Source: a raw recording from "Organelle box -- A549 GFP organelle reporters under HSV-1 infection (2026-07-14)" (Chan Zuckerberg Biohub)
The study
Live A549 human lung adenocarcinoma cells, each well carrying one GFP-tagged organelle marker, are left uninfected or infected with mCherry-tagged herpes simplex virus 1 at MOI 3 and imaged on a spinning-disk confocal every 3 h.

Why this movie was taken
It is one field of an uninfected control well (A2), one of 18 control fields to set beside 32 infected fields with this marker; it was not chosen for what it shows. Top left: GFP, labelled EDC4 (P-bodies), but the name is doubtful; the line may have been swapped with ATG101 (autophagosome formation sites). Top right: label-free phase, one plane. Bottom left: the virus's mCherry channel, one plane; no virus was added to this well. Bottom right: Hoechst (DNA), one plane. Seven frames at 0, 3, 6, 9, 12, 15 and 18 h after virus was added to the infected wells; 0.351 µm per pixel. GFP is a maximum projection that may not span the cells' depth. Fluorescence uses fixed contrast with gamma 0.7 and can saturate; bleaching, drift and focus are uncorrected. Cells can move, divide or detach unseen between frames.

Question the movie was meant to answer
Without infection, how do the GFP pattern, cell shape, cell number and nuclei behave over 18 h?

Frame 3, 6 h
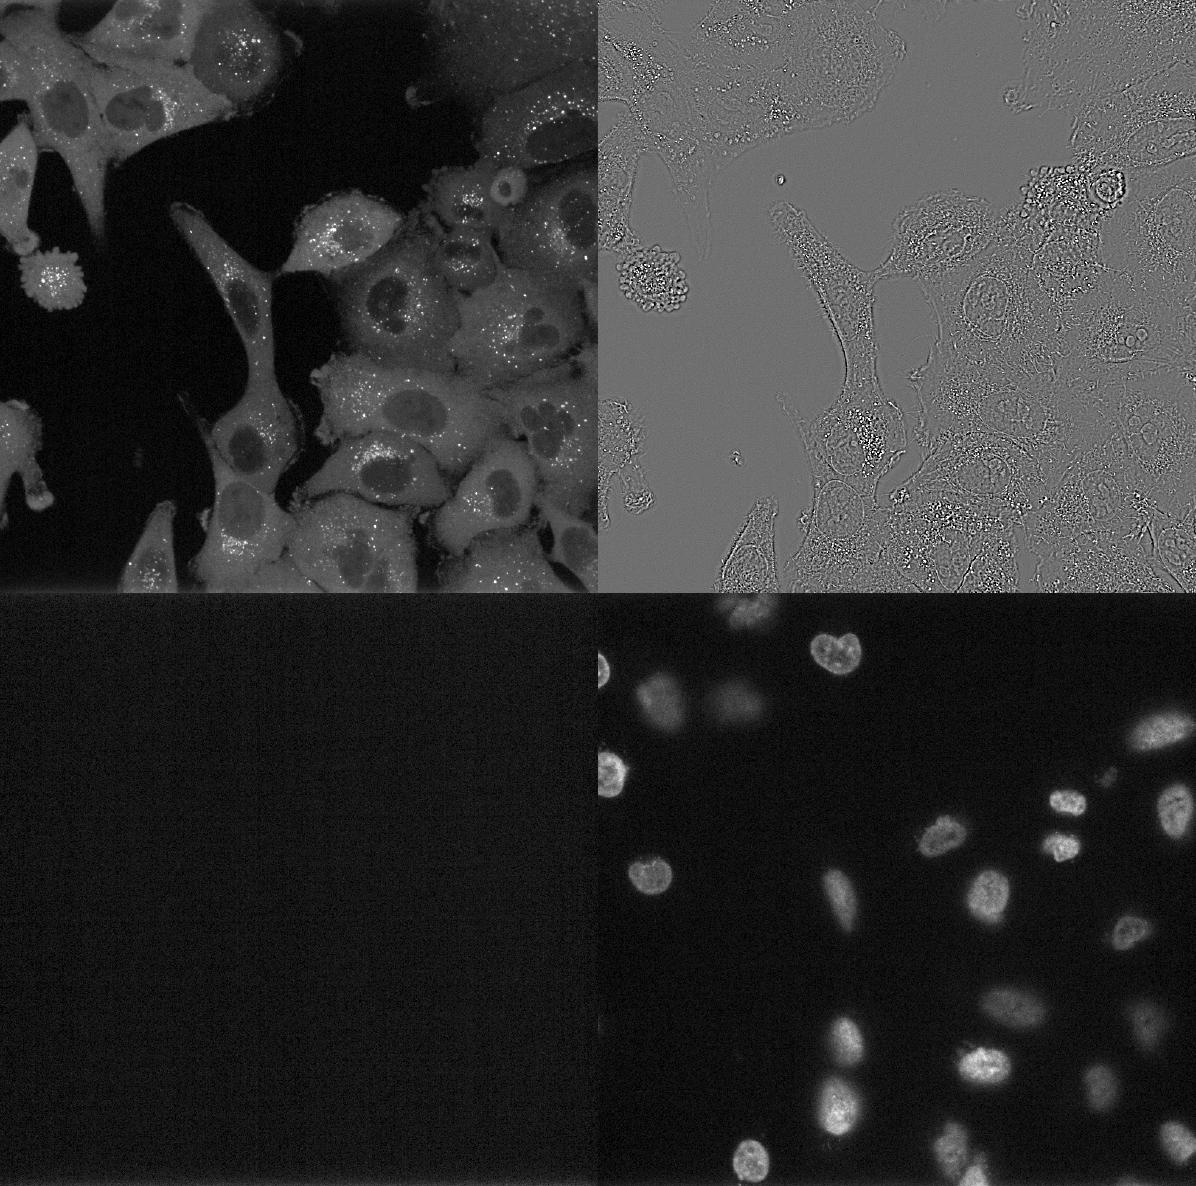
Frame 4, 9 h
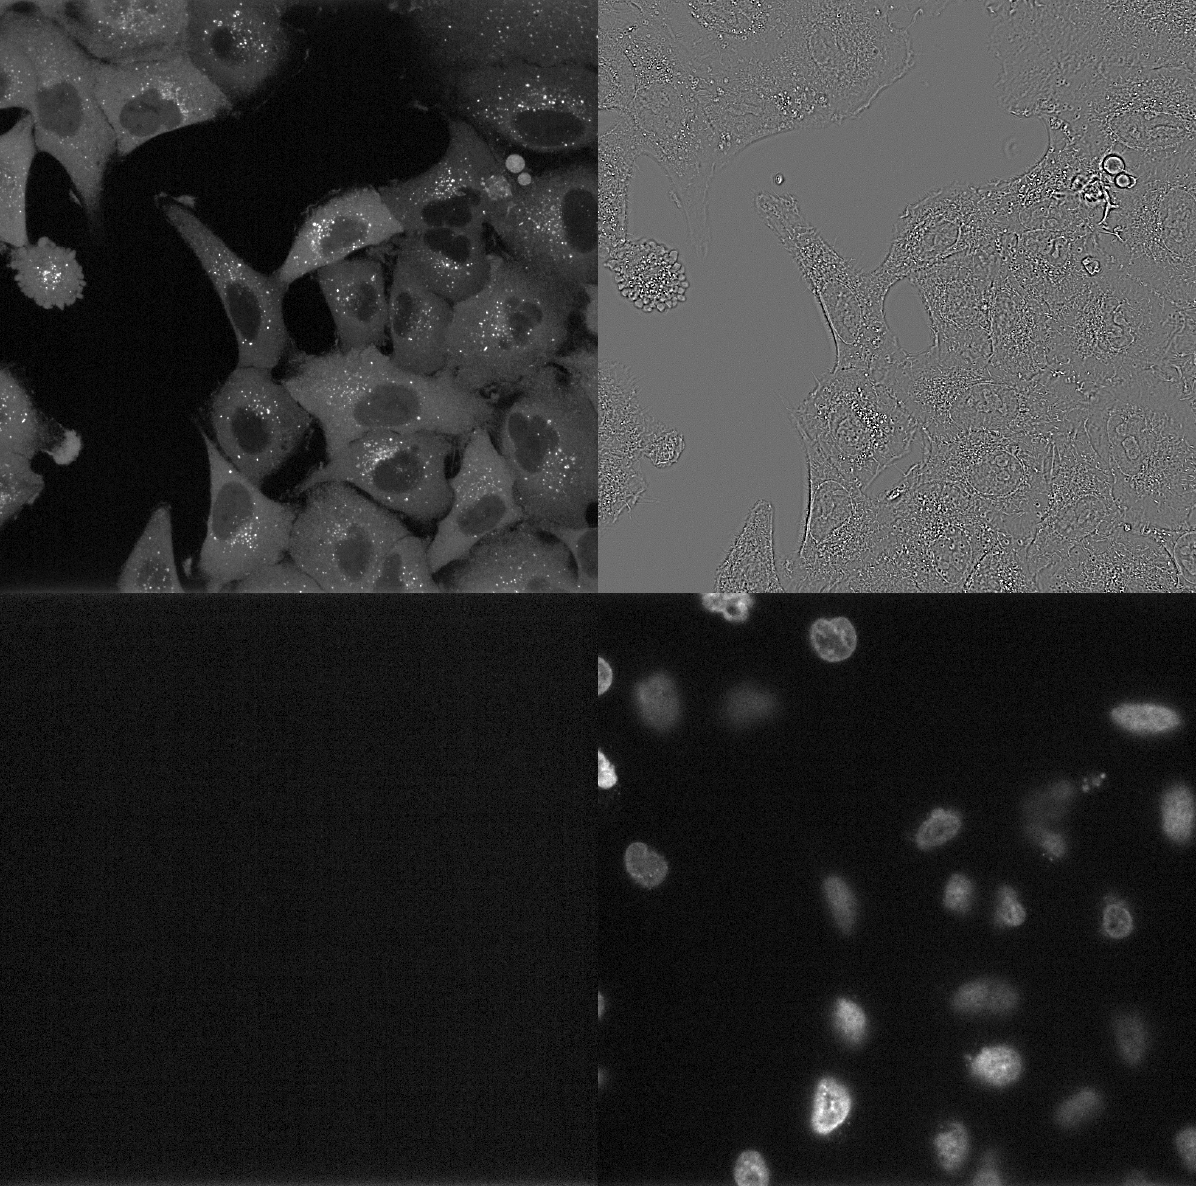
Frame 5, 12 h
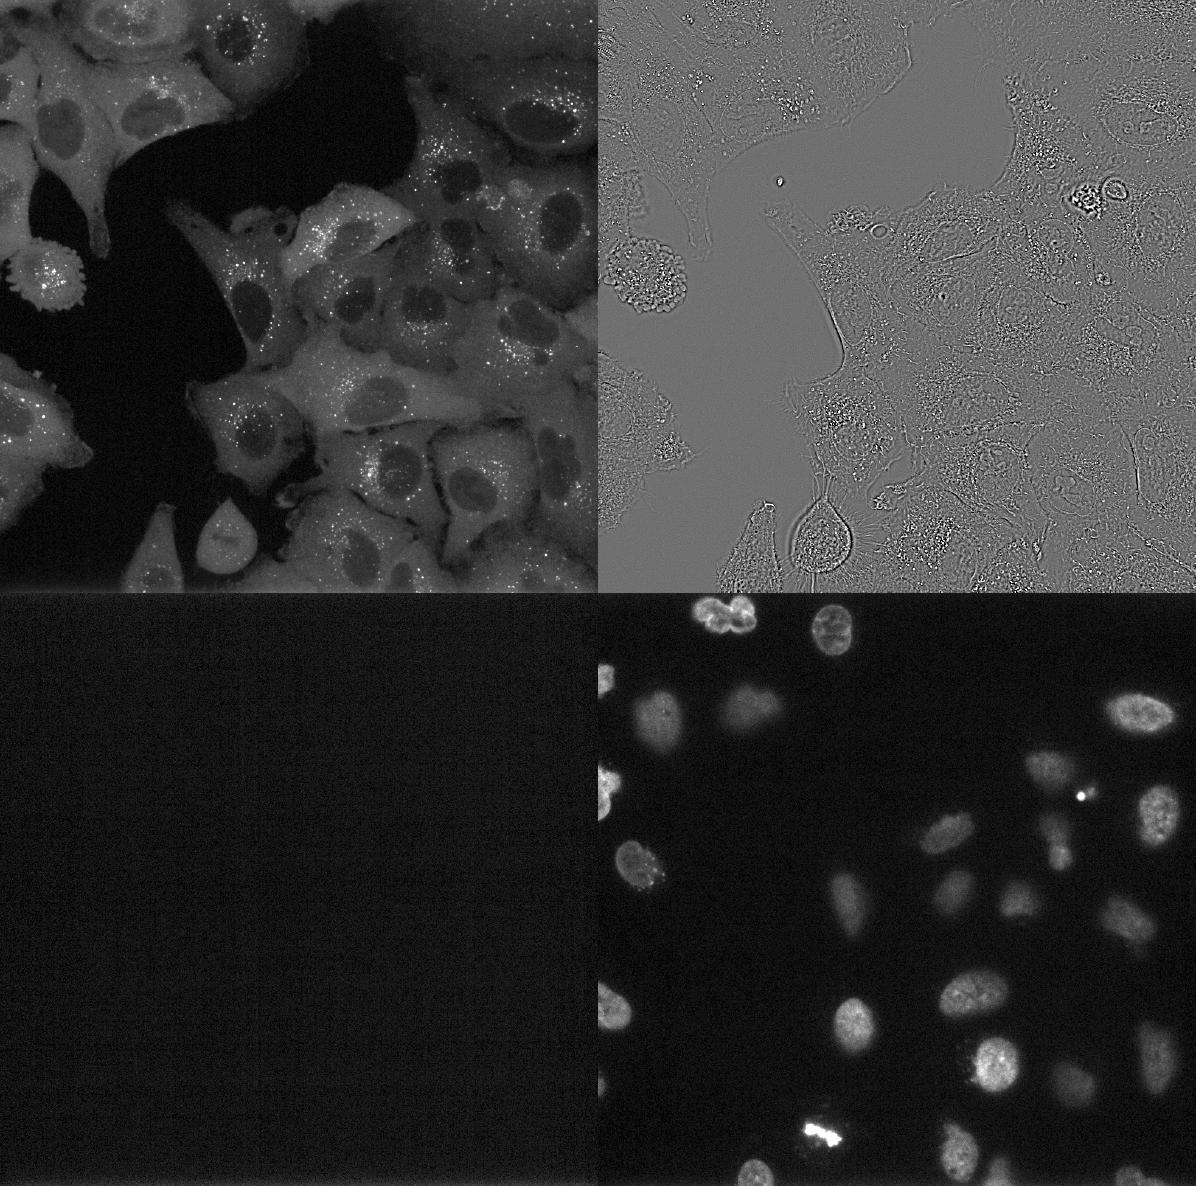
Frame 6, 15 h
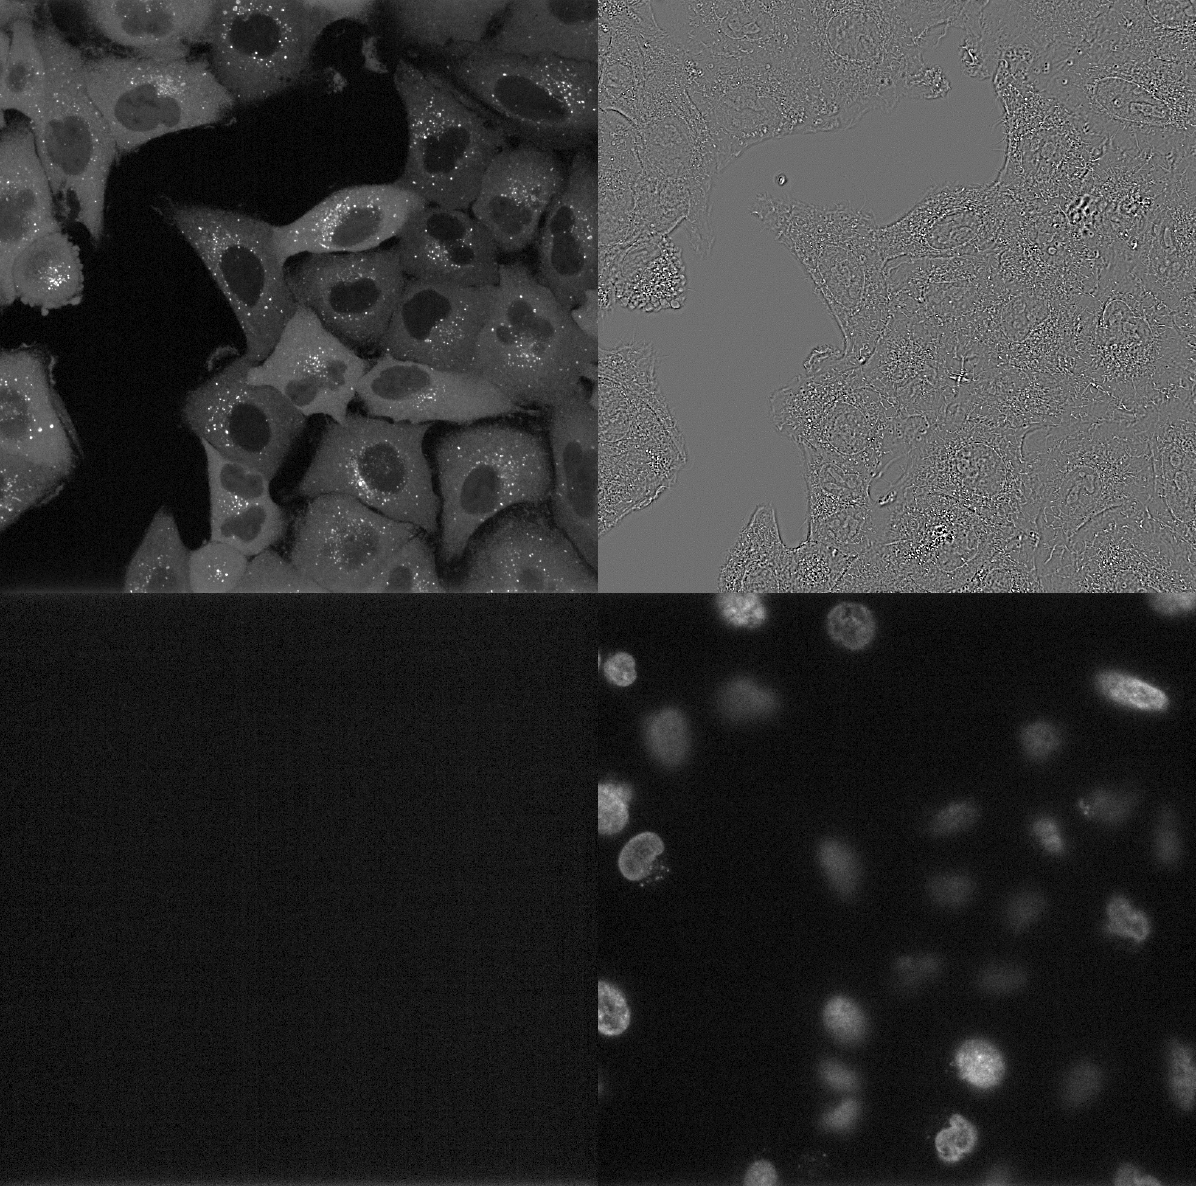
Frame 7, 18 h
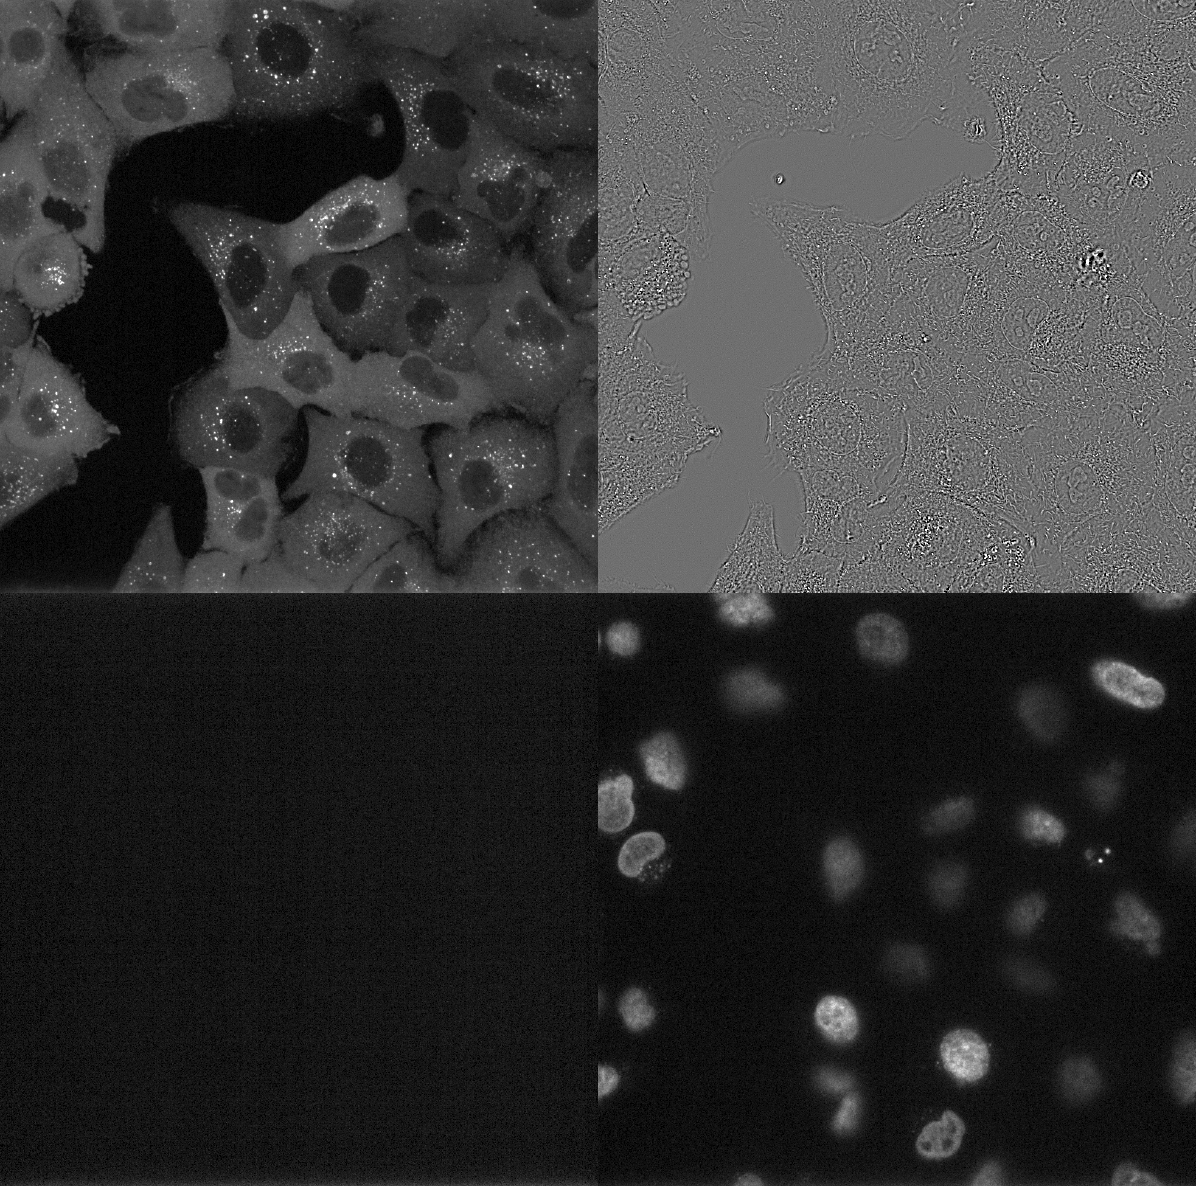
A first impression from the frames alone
An uninfected mitosis seems to end in a binucleate cell. Seen: a rounded cell with a bright chromosome bar at 12 h is replaced by two lobed nuclei in what looks like one cytoplasm. No GFP boundary lies between them at 15 or 18 h, and the nuclei move closer together. The other inferred daughter pairs separate into distinct, spread cells within one interval. Established: furrow ingression normally follows anaphase within minutes, so a shared cytoplasm over two frames suggests furrow failure or regression. Inference: the cell divided in a narrow strip between neighbours and bare substrate, and such failures could feed the multinucleate cells present at 0 h. It matters as a baseline because multinucleation in infected wells could be misread as virus-induced fusion.

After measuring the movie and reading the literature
Dividing uninfected cell seems to leave two nuclei
One uninfected lung cancer cell was caught dividing at 12 h and was followed by a cell with two nuclei in what looks like one body, but a bright round cell that appeared on the other side of the division plane may be its sister, so a simple failure to split in two is not shown.

The tests that would settle this cannot be run: no membrane marker, no photobleaching, no frames between 12 and 15 h, no DNA content, and the frame cuts off the cell that matters. One event, in one of four control fields opened, is all there is.

What is seen: an uninfected A549 cell at the lower edge of the sheet is in interphase at 9 h, rounded with a chromosome bar at 12 h, and replaced by two lobed nuclei at 15 and 18 h. Both GFP and Hoechst show two nuclei, so projection did not create them. No GFP valley or clear phase line separates them, and puncta gather between them, 1.72- and 1.86-fold over area expectation, against 0.15-1.00 in nine sister pairs.

Two results weaken the claim of one cytoplasm. Real or inferred sister pairs can lack a GFP boundary for a frame, and a maximum projection can hide a slanted membrane. The puncta test was not validated: cells picked by eye as binucleate-like scored from 0.14 to 1.59, though the lowest shows a phase line and may be two cells. I put shared cytoplasm at about 80%.

How it arose is open, and the geometry goes against simple furrow failure. At 15 h a bright round cell, absent at 12 h, touches the binucleate cell. The two lie on opposite sides of the 12 h plate, on a line 1 degree from its normal, whereas both nuclei lie on one side. The nuclei's midpoint moved 14.9 µm, more than in any of seven comparison divisions (1.5-6.4 µm), six of which left daughters on opposite sides; field drift was about 1.7 µm. The midpoint of the binucleate and round cells moved only 2.9 µm. Hoechst specks are also stronger in the round cell. So the round cell may be a sister and the division unequal or tripolar (about 43%). Against this, outlines were hand-drawn, the cell could have walked in from below, about 19% of cell area is equally bright, and the 12 h figure is a plain bar. Furrow failure with an unrelated neighbour remains about 37%, and two unresolved cells about 17%. Nuclear areas fit either route.

No clear repeat was found in three other control movies; one division there is undecided. Any role of confinement, Hoechst or light, and any link to the multinucleate cells at 0 h, is untested.

The record is silent and has no paper. The nearest opened work, PMC2669054, filmed furrow reversal giving binucleate tumour cells; only another unresolved example, in A549, is left here. It is a mild caution that two nuclei in an infected well need not mean viral fusion.

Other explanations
(1) First reader's reading: both nuclei are the two daughter sets, the furrow failed or regressed, and the round cell is an immigrant. About 37%. For: simplest route, known in other tumour cells; each nucleus is 0.46-0.58 of parent area, within the 0.42-0.80 of most usable daughter outlines (one B2 pair is larger, about 1.0-1.2). Against: both nuclei on one side of the plate, the shift of 14.9 µm, and the coincidence of the round cell's arrival. The area fit is equally good for a three-way division.
(2) Two separate daughters with an unresolved boundary. About 17%. For: GFP missed boundaries in other pairs; two of the three eye-picked binucleate-like control or infected cells did not reproduce the puncta pattern consistently. Against: no line in 2 frames in GFP or phase, and puncta between the nuclei.
(3) Fusion, or replacement by an older binucleate cell: about 3%. None is nearby at 12 h.
(4) Projection or display: two nuclei cannot come from it, since both channels show them. But the GFP maximum projection could hide a slanted or overlapping membrane and so could produce the apparent shared cytoplasm; the single defocused Hoechst plane and the frame edge could hide a third nucleus.

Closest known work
Nearest, opened in passages: PMC2669054. Video of myxofibrosarcoma lines at 15 min shows constriction that stops and reverses, leaving two nuclei in one cytoplasm. Same outcome in untreated tumour cells; there the furrow reversal was seen, here it was not. What is left as new is only one incompletely resolved A549 example.
PMC5438690 (opened in passages): binucleate cells from unsuccessful mitosis in TSA/pc, Hek293 and HeLa spheroids, fewer in 2D; not A549.
PMC4910772 (opened in passages): MDA-435, binucleates by disturbed cytokinesis with nanotubes, 0 in untreated cells.
PMC6199859 (opened in passages): A549, staurosporine gives polynucleated cells; a significant fraction in treated but not untreated cultures.
PMC10620154 (opened, a check, no passage matched; abstract only used): light causes mitotic defects.
PMC11755469 (abstract only): two neighbours can be mistaken for one binucleate cell.
PMC13325660 (abstract only): spontaneous viable multipolar mitosis, the class of the favoured route.

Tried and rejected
GFP dip as sole proof of shared cytoplasm: rejected, since it misses real or inferred boundaries. Puncta between nuclei as a specific binucleate marker: not validated, eye-picked binucleate-like cells ranged 0.14-1.59. Integrated Hoechst for DNA content: rejected, single plane and defocus. Local-threshold area of the upper nucleus leaked and was replaced by a fixed threshold; it does not choose between routes. A B2 field 8 pair as second case: rejected, a phase line persists. First geometry script failed and was rerun.

